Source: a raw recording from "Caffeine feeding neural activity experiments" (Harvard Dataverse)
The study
Five starved, tethered adult female Drosophila were imaged in 4-min trials before, during and after drinking sucrose alone (one fly) or sucrose with 8 mg/ml (one) or 40 mg/ml caffeine (three), to record neural activity and behaviour around feeding. Trials of one fly are repeated measures.

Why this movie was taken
It is a late trial of the sucrose-only control fly (starved 21-23 h), starting 40.7 min after the start of the trial in which it was fed 8 mg/ml sucrose; no feeding is scheduled here. All neurons express GCaMP6f and tdTomato. Top left: two-photon cross-section of the cervical connective, dorsal up (inferred), 0.48 µm/px across; green GCaMP6f (calcium), magenta tdTomato (anatomy), not motion-corrected. Axons appear as ellipses; the paired giant fibres lie at the dorsal midline. Top right: motion-corrected GCaMP dF/F (black 0 or less, blue 40%, red 100%, orange 200%, yellow 300%, white 400% or more); F0 is the mean of this trial's dim frames; residual motion can mimic signal, mainly at edges. Bottom: side camera, head right, fly on an air-supported ball. 243 frames, 0.986 s each, 0-239.5 s, each averaging 16 scans; camera frames are averaged over the same bins, so steps are not resolved.

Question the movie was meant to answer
When and where, if at all, does calcium signal change in the connective in this control trial, and how does it relate to the fly's visible behaviour?

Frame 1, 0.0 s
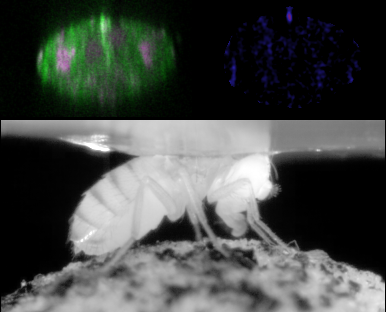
The cervical connective is the fly's neck cable. Descending axons carry commands from the brain to motor circuits of the ventral nerve cord, while ascending axons return information about limbs, body state and probably the gut. Spikes open voltage-gated calcium channels, so GCaMP6f reports recent axonal activity, smoothed over hundreds of milliseconds or more, while tdTomato shows the axons whether or not they fire. The paired giant fibres, escape-command axons, are probably the two large, GCaMP-poor round profiles flanking the dorsal midline. In another fly of this dataset, fed sucrose with a high caffeine dose, a recording begun about 38 minutes after its feeding trial opens with most of the connective bright for roughly 30 s. This trial asks whether anything similar occurs about 40 minutes after sucrose without caffeine.

At this moment the population is near baseline: most of the cross-section shows no rise or scattered patches up to roughly 40%, close to noise. The exception is a small dorsal midline spot near 65%, perhaps a few active axons, though its position at the tissue edge makes motion possible; the faint lateral rims are more suspect still. The fly stands, its legs sharp within the averaged bin, with its proboscis extended. Its abdomen is full and rounded, consistent with a recent meal, but eggs could also distend it.

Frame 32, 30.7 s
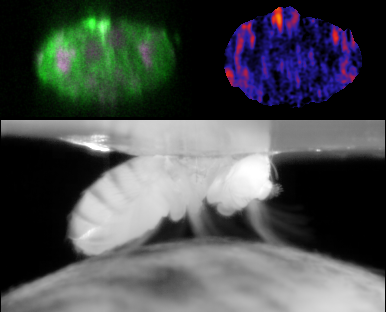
The fly has switched from standing to vigorous leg movement, probably walking, and axons across the connective have become active with it. While it stood, through about 26 s, it repeatedly extended and retracted its proboscis every two or three seconds, yet the population stayed near baseline and the early dorsal spot faded. Resting flies often make such spontaneous extensions (PMC10076225).

A dorsal-midline group led the change. It reached about 50% at 27.7 s, as the abdomen shifted but before the ball turned, and about 180% at 29.7 s as legs and ball blurred, when the flanks had only spots near 100%. By 30.7 s it was near 190% and bands along both flanks were around 100%, with mostly 40% or less between them. The midline axons may therefore carry a starting or postural signal, while descending drive and ascending leg feedback probably both contribute to the flanks; the lead is only one or two frames.

The bilateral pattern and the newly bright dorsal profile in the raw GCaMP support real activity, though residual motion may inflate the rims. The giant fibres remain dark, giving no sign of escape recruitment. Coupling to movement fits locomotor arousal better than a feeding-related wave; persistence after stopping would challenge that.

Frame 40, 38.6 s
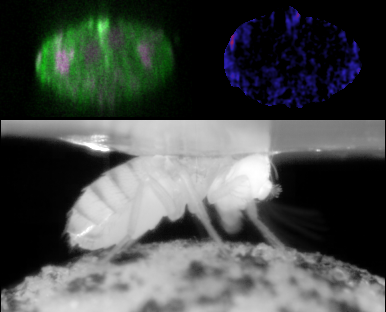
The fly has stopped walking, at least for a moment, and the population calcium rise has ended with its vigorous leg movement. As the ball slowed between 33.6 and 35.6 s, the active axons changed: the dorsal-midline signal weakened, while one dorsolateral flank peaked near 300% at 34.6 s and both ventrolateral flanks stayed near 70-100%. At least one foreleg was then sweeping ahead of the head while others supported the body, so foreleg commands and sensory feedback probably replaced some walking activity. The asymmetry could reflect one-sided leg use, though tissue motion at the rim may contribute.

At 37.6 s the ball had slowed further, yet flank signals persisted with the foreleg blur. By 38.6 s that blur was fainter and calcium was close to baseline, a drop fast enough for GCaMP6f decay and unlike a prolonged feeding-related wave. The proboscis has re-extended without a broad rise; its motor neurons lie in the brain, so their axons bypass the connective. Some ascending axons do follow proboscis extensions, but they ramp slowly over trains of them (PMC10076225).

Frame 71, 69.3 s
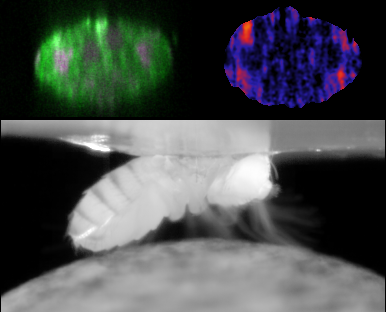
The fly has returned to walking in bouts, so the stop at 38.6 s was only a pause, and its flank axons again tend to be most active when its legs move vigorously. GCaMP reaches about 150-200% in one dorsolateral group at 43.5 s and again at 69.3 s, with both ventrolateral flanks raised. Between them, at 60.4-62.3 s, the fly stands and the connective is at baseline, except for a dorsal-midline group that brightens to about 110% by itself. The dorsolateral profile also brightens in raw GCaMP at 69.3 s, favouring real axonal activity over edge motion.

At 48.5 and 64.3 s the ball already moves but calcium is weaker. Both moments come within about two seconds of restarting after a stand, so GCaMP6f may simply still be rising. Dorsal-midline axons are active at 53.4 s as the ball slows and during the stand, yet weaker at 69.3 s, so they probably carry something other than walking speed. Foreleg blur at 53.4 s without broad flank activity weakens my suggestion that foreleg use sustained it. Giant fibres stay dark, and no prolonged wave appears.

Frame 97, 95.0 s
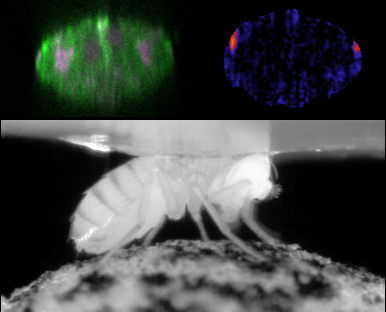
The fly ran one more long movement bout and stopped, and most axon activity rose and fell with it. At 73.2 and 78.2 s a foreleg swept ahead of the head over a nearly still ball while calcium fell well below its walking level, so foreleg sweeping alone does not drive the bilateral flank signal. The strongest sweep, at 76.2 s, came with a one-sided dorsolateral spot near 200% and a ventral spot near 70%, but the connective was displaced by about 4 µm then, so motion may explain both. By 82.1 s the ball turned modestly, yet the connective was at its quietest. Flank and dorsal-midline axons became active at 86.1 and 91.0 s, when several legs and the abdomen moved vigorously, with one dorsolateral group near 300%. They probably track overall motor effort and body feedback better than ball motion.

By 95.0 s the fly stands and the population is near baseline, except for a lateral pair still at about 150% and 100%. This pair had climbed through the bout to roughly 220% and 175% at 93.0 s, so it is a slow carry-over from movement rather than a response to stopping. The stronger side also brightens in raw GCaMP with the connective back in place, which favours real activity. Giant fibres stay dark, and no prolonged wave appears.

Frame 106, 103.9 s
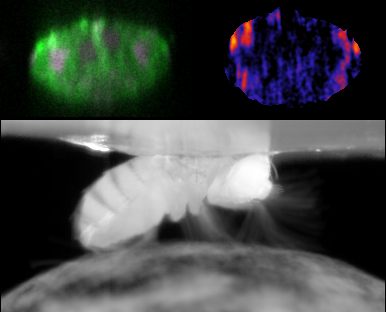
The fly walked in two bouts separated by a brief stop, and its flank axons followed both. At 97.0 s several legs and the ball were moving, with both flanks raised to roughly 100%; by 99.0 s the ball was almost still and most of the connective was near baseline, although a foreleg still swept ahead of the head. This again argues against foreleg sweeping alone driving the flank signal.

Vigorous running resumed at 100.0 s, and from about 101 s the abdomen was drawn in and downward while a hindleg began to trail and sweep behind it. The flanks kept strengthening to about 100-200% by 103.9 s with the ball still moving, consistent with calcium building up during sustained effort. Hindleg sweeping mixed with stepping therefore does not by itself suppress the flank axons. A dorsal profile beside the midline also brightens in raw GCaMP, suggesting added axonal activity.

The lateral pair stayed raised through walking and the brief stop, peaking with the flanks at 103.9 s; slow decay or tonic firing could explain this. Giant fibres stay dark, and the return toward baseline at 99.0 s argues against a prolonged wave.

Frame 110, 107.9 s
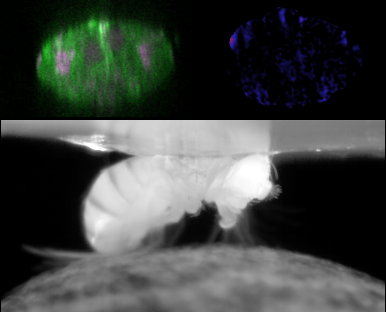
The fly has changed from whole-body stepping to sweeping its hindlegs behind a rounded abdomen, and its axon population has fallen almost silent. At 105.9 s the ball had slowed and the legs were less blurred, yet dorsolateral axons stayed near 100-200% and one dorsal-midline group strengthened to about 155-175% while the ventrolateral flanks weakened. By 106.9 s the hindlegs were sweeping behind the abdomen, the proboscis had extended and most of the flank signal had collapsed.

At 107.9 s the population is near baseline although the legs and ball are still moving. The abdomen was already drawn in while the flanks were bright, so neither ball motion nor abdominal posture explains the fall; the change in which legs work, and how, fits better. In recordings restricted to descending axons from the brain, most encode walking and none is best explained by hindleg or abdominal movements (PMC9605690). The bright dorsolateral profile also dims in raw GCaMP, favouring a real decline, though the connective shifted with the posture change.

The lateral pair has also faded, to a small remnant on one side, so tonic firing now looks unlikely. Giant fibres stay dark, and this fall within about two seconds is unlike a prolonged feeding-related wave.

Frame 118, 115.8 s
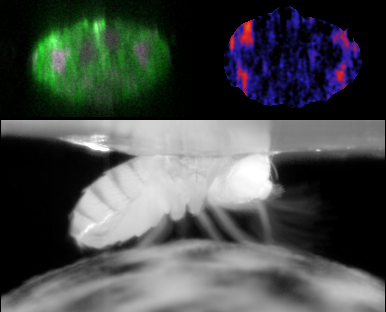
The fly has stopped and started walking again, and its flank axons have been recruited once more. Through 108.9 s it kept sweeping its hindlegs behind the abdomen with its proboscis out, and the flanks stayed near baseline. One dorsal-midline group recovered during this sweeping, to about 65% at 108.9 s and 100% at 109.9 s, so it is not tied to the flank signal. Hindleg sweeping probably needs less of the walking drive carried by flank axons, or less forceful stepping feedback reaches them.

By 110.8 s the proboscis had retracted as the ball slowed, with a small flank rise and the midline group still near 85-100%. At 111.8 s the fly stood still; the midline group went quiet and the flanks faded to a remnant. Its abdomen had already lengthened, so that posture alone does not drive the signal. Walking resumed by 112.8 s, and calcium built over about 3 s to roughly 100-150% in dorsolateral and ventrolateral groups on both sides, consistent with GCaMP6f accumulation or increasing effort. Raw GCaMP brightens on the stronger dorsolateral side, although the connective shifted. Giant fibres stay dark, and no prolonged wave appears.

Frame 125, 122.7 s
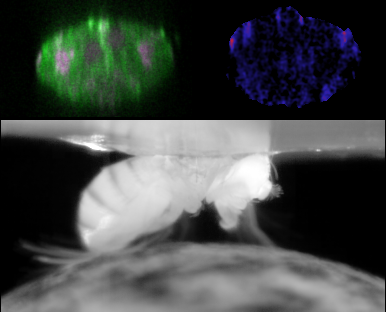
The fly has gone through one more slowing and burst of walking into a second episode of hindleg sweeping with little flank activity. At 116.8 s the ball had slowed, and dorsolateral axons at about 110-130% declined only partly by 117.8 s, in keeping with a lull rather than a full stop. Walking picked up by 118.8 s and both flanks were recruited again, with one dorsolateral group above 200% at 119.8 s.

By 120.7 s the abdomen had rounded and the hindlegs were sweeping behind it; flank calcium persisted there, then fell over the next two seconds. At 122.7 s the proboscis is out, the hindlegs and ball still move, and the population is near baseline apart from a few small rim spots. This repeats the combination at 106.9-108.9 s, suggesting a distinct motor state, perhaps hindleg grooming or pushing at the ball with weaker walking drive. The fall trails the change in leg use by a second or two, as expected if the indicator decays after the drive stops. Proboscis extension accompanies the low activity, but cause is unclear. The dorsolateral profile also dims in raw GCaMP, although the connective shifted. Giant fibres stay dark, and no prolonged wave appears.

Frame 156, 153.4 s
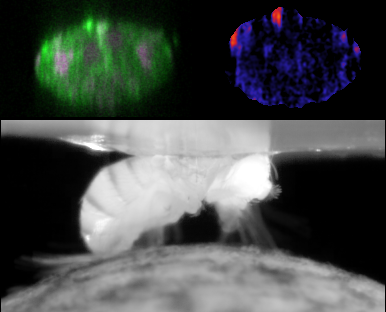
The fly sweeps its hindlegs with little broad axonal recruitment, stands, sweeps again, and then breaks into a walking bout that recruits the flanks as strongly as any so far. From 124.7 to 129.6 s and again at 143.5 s, with the hindlegs blurred behind a rounded abdomen, one small dorsal-midline group pulses to roughly 100-150% while the flanks stay near baseline. It is silent when the fly stands at 131.6-133.6 s and during leg movement with a lengthened abdomen at 138.6 s, so it may report hindleg or abdominal state; its weak signal at 122.7 s cautions against a fixed link. A separate lateral profile, at about 70-140%, behaves differently: it persists through the stand, so it does not need leg movement.

Whole-body stepping recruits both flanks from 145.5 to 152.4 s. At 150.4 s dorsolateral axons reach about 200% and ventrolateral axons about 100% on both sides, in a sharp raw GCaMP image, so this is not merely tissue smear. By 153.4 s the flanks are falling, with the midline group near 150% and one dorsolateral group near 130%. At 143.5 s the proboscis is retracted while the flanks stay quiet, so proboscis extension is not required for the low-signal state. Giant fibres stay dark, and no prolonged wave appears.

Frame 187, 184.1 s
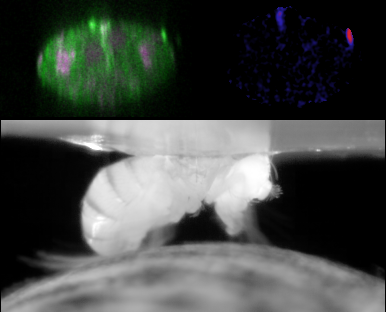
The fly keeps alternating between whole-body stepping and hindleg sweeping, and by the end the low-signal hindleg state dominates. At 158.3 s several legs and the ball moved vigorously, and one dorsal-midline group neared 150%; by 159.3 s a dorsolateral group reached about 200% and both ventrolateral flanks about 80-100%. By 163.3 s most axons were near baseline despite continued leg movement. At 168.2 s the fly supported itself on nearly still legs while a foreleg swept ahead, with only modest flank signal, and a single second of stepping at 169.2 s raised both flanks again.

From about 171 s the hindlegs sweep behind a rounded abdomen, the proboscis is mostly out and the ball moves, yet the population stays almost silent to 184.1 s. Within this state the midline group pulses to about 90% at 173.2 and 177.2 s and fades near 163-165 and 181-182 s. It is therefore favoured by the hindleg state but does not follow every sweep. One lateral profile flickers, near 130% at 165.3 s and 100-125% at 178.1, 183.1 and 184.1 s with quiet gaps between, and is distinct in raw GCaMP; its independence from the flanks suggests a small separate axon group. Giant fibres stay dark, and no prolonged wave appears.

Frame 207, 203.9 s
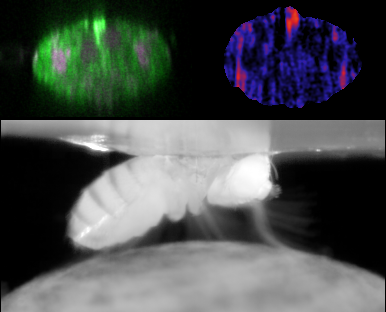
The fly has shifted from low-signal hindleg movement through a brief stand to vigorous whole-body stepping, and a different set of dorsal axons has become active. Through 196.9 s, with the abdomen rounded, most of the population stayed quiet apart from a modest flank rise at 194.0 s. One small dorsal group reached about 100% at 191.0 s, even as the legs slowed. At 200.9 s the fly stood with its proboscis out, and that group and nearly all others were near baseline.

By 203.9 s the proboscis had retracted, the abdomen had lengthened and the legs and ball were blurred. Both flanks rose to about 100%, while a dorsal profile nearer the midline brightened in raw GCaMP and its neighbour dimmed. My "dorsal-midline group" therefore probably combined at least two axon groups with different motor associations. Streaky tissue smear makes the weak, broad rise uncertain.

The lateral profile vanished by 191.0 s, so it was transient or moved out of plane. Giant fibres stay dark, and no prolonged wave appears.

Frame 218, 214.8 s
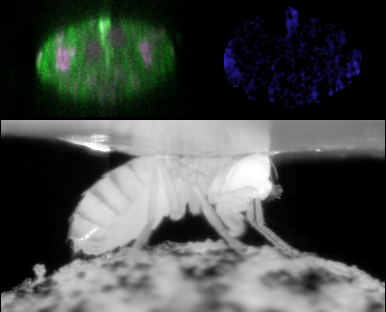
The fly has gone from whole-body stepping through foreleg sweeping to a full stand, and its axon population has fallen nearly silent. By 205.9 s the ball was still while a foreleg swept ahead of the head. The flanks had already weakened, but dorsal-midline axons stayed near 100%. At 207.8 s the fly was almost still, its proboscis out and calcium near baseline.

Foreleg sweeping then resumed with modest ball motion. Flank activity was low at 209.8 s, yet one dorsolateral group neared 200% at 210.8 s before a weak bilateral rise at 212.8 s. Foreleg movement alone therefore still does not predict broad recruitment. A small ventral spot appeared at 205.9, 209.8 and 210.8 s with the sweeping, possibly foreleg-related axons, though the connective shifted in those same frames.

At 214.8 s all visible legs are still, the proboscis is out, and only faint dorsal-midline and lateral signal remains. Giant fibres stay dark. This quiet argues against a prolonged wave.

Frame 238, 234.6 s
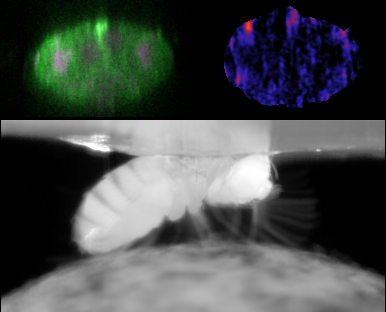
The fly has gone from standing through two spells of movement to vigorous whole-body stepping, and its axons have followed with a delay. At 217.7 s the legs and ball had just begun to move fast and the flanks showed only a weak rise; a second later they reached about 70-100% although the ball had already slowed. Onset lag of the indicator can therefore explain moving legs with little calcium. At 219.7 s the fly swept its forelegs over a still ball, and one dorsal-midline group near 100% outlasted most of the flank signal. At 224.7 and 227.6 s the forelegs moved less vigorously over a slow ball while calcium was near baseline. No ventral spot accompanies these milder sweeps, so my tentative link between that spot and foreleg sweeping remains untested.

Stepping resumed around 229 s. At 229.6 s a midline group neared 100% and a dorsolateral spot about 120-150%, but the connective was displaced in that frame. At 231.6 s the midline reached only about 65% and the flanks stayed weak. At 234.6 s the abdomen is drawn in, one dorsolateral group reaches about 130-150% and other flank groups about 70-90%. The rise over several seconds fits growing effort or accumulating calcium. Tissue shift and smear may inflate the rims. Giant fibres stay dark, and no prolonged wave appears.

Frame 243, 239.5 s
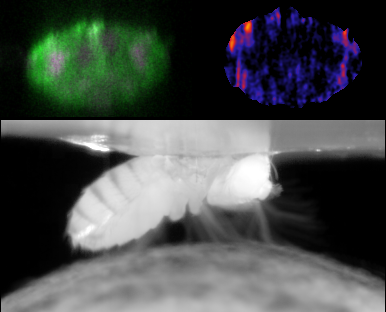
The fly has completed one more slow-and-go cycle, and its flank axons have followed within about a second. Stepping continued through 236.5 s with both flanks raised; one dorsolateral group peaked above 200% at 235.5 s and both ventrolateral flanks at about 90% at 236.5 s. By 237.5 s the ball had slowed and the middle and hindlegs bore the body while a foreleg swept ahead. Calcium fell, but at 238.5 s the flanks still held about 50-100%. When whole-body stepping resumed at 239.5 s, one dorsolateral group rose again to about 200% and the other flank groups to about 80-100% within one frame, helped by this remaining signal. The abdomen stayed lengthened throughout, so that posture does not set the signal.

At 235.5 and 239.5 s, when the connective shifted by about 4 µm, one dorsal-midline group weakened as its neighbour brightened. Motion could produce that swap here, although the two groups also separated earlier when the connective was nearly in place.

Overall, calcium in this trial rises in brief, movement-linked episodes, mainly along the flanks. Giant fibres stayed dark and no prolonged wave appeared, though a steady elevation would be hidden by the within-trial baseline.

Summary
Descending axons in the cervical connective carry motor commands from the brain, while ascending axons return leg and body state. GCaMP6f reports their recent calcium with a lag. For about 27 s the fly stood and repeatedly extended its proboscis, and its axons stayed near baseline. From 29.7 s it alternated whole-body stepping, foreleg sweeping, hindleg sweeping and standing. Vigorous stepping usually recruited dorsolateral and ventrolateral axons on both sides, to about 70-200% and near 300% at 34.6 s. This activity fell within one to a few seconds of stopping (38.6, 60.4, 99.0 s). Around 107-109 s and through much of 122-198 s the hindlegs swept behind a rounded abdomen with little broad recruitment, interrupted by walking that raised both flanks (145-152, 159 and 169 s). Stepping raised the flanks again at 203.9 s, standing quieted them by 214.8 s, and both were active at 239.5 s. Dorsal-midline axons followed a partly separate course. The probable giant fibres stayed dark throughout.

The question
The movie answers this partly. Calcium changes in brief episodes, mainly along both flanks and in dorsal-midline axons, and no prolonged wave crosses the connective: at most about a fifth of the cross-section exceeds 50% at once. In contrast, a high-caffeine fly of the same dataset shows most of the connective bright for about 30 s. The same sucrose fly at 19 min and an unfed fly show similar brief episodes, so these need not follow from feeding. Flank activity accompanies vigorous stepping (115.8, 150.4, 239.5 s) and is low during standing (0.0, 214.8 s), although a lateral pair carried over to 95.0 s. Leg or ball motion alone does not predict it (107.9, 184.1 s). Tissue shifts leave rim amplitudes uncertain, though stepping frames with little shift still show raised flanks. Roughly 1 s averaging leaves the lead or lag between calcium and movement mostly unresolved. F0 comes from this trial, so a steady elevation would be missed. One trial of one fly cannot establish sucrose or caffeine effects.

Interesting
1. Leg blur came with very different flank activity: ventrolateral axons averaged about 10% during hindleg sweeping with a rounded abdomen, but about 50% during stepping with a lengthened one. Descending axons mostly encode walking, not hindleg or abdominal movement (PMC9605690), so hindleg grooming or pushing may need less descending drive. Confidence is moderate, because calcium outlasts each switch by a second or two. Fast multi-view leg tracking with tdTomato-normalised calcium could test it.

2. Dorsal-midline axons include at least two groups. One pulsed during hindleg sweeping with quiet flanks (128.7, 143.5 s), was mostly silent in standing, and led the flanks at the first walking onset (29.7 s). Its neighbour was active alone during a stand (62.3 s) and strongest with stepping at 203.9 s. They may carry separate command or body-state signals. Confidence is moderate for the separation, since tissue shifts can mimic a swap, and low for its meaning. Faster imaging of sparse descending or ascending lines, then silencing, would help.

3. The proboscis was often out during quiet (0.0, 207.8, 214.8 s) and retracted during vigorous stepping (115.8, 203.9, 239.5 s). Resting flies commonly make spontaneous extensions (PMC10076225), and feeding and walking circuits may inhibit each other. Confidence is low, because the flanks were also quiet with it retracted (143.5 s). Activating proboscis motor neurons during walking while imaging the connective would test this.

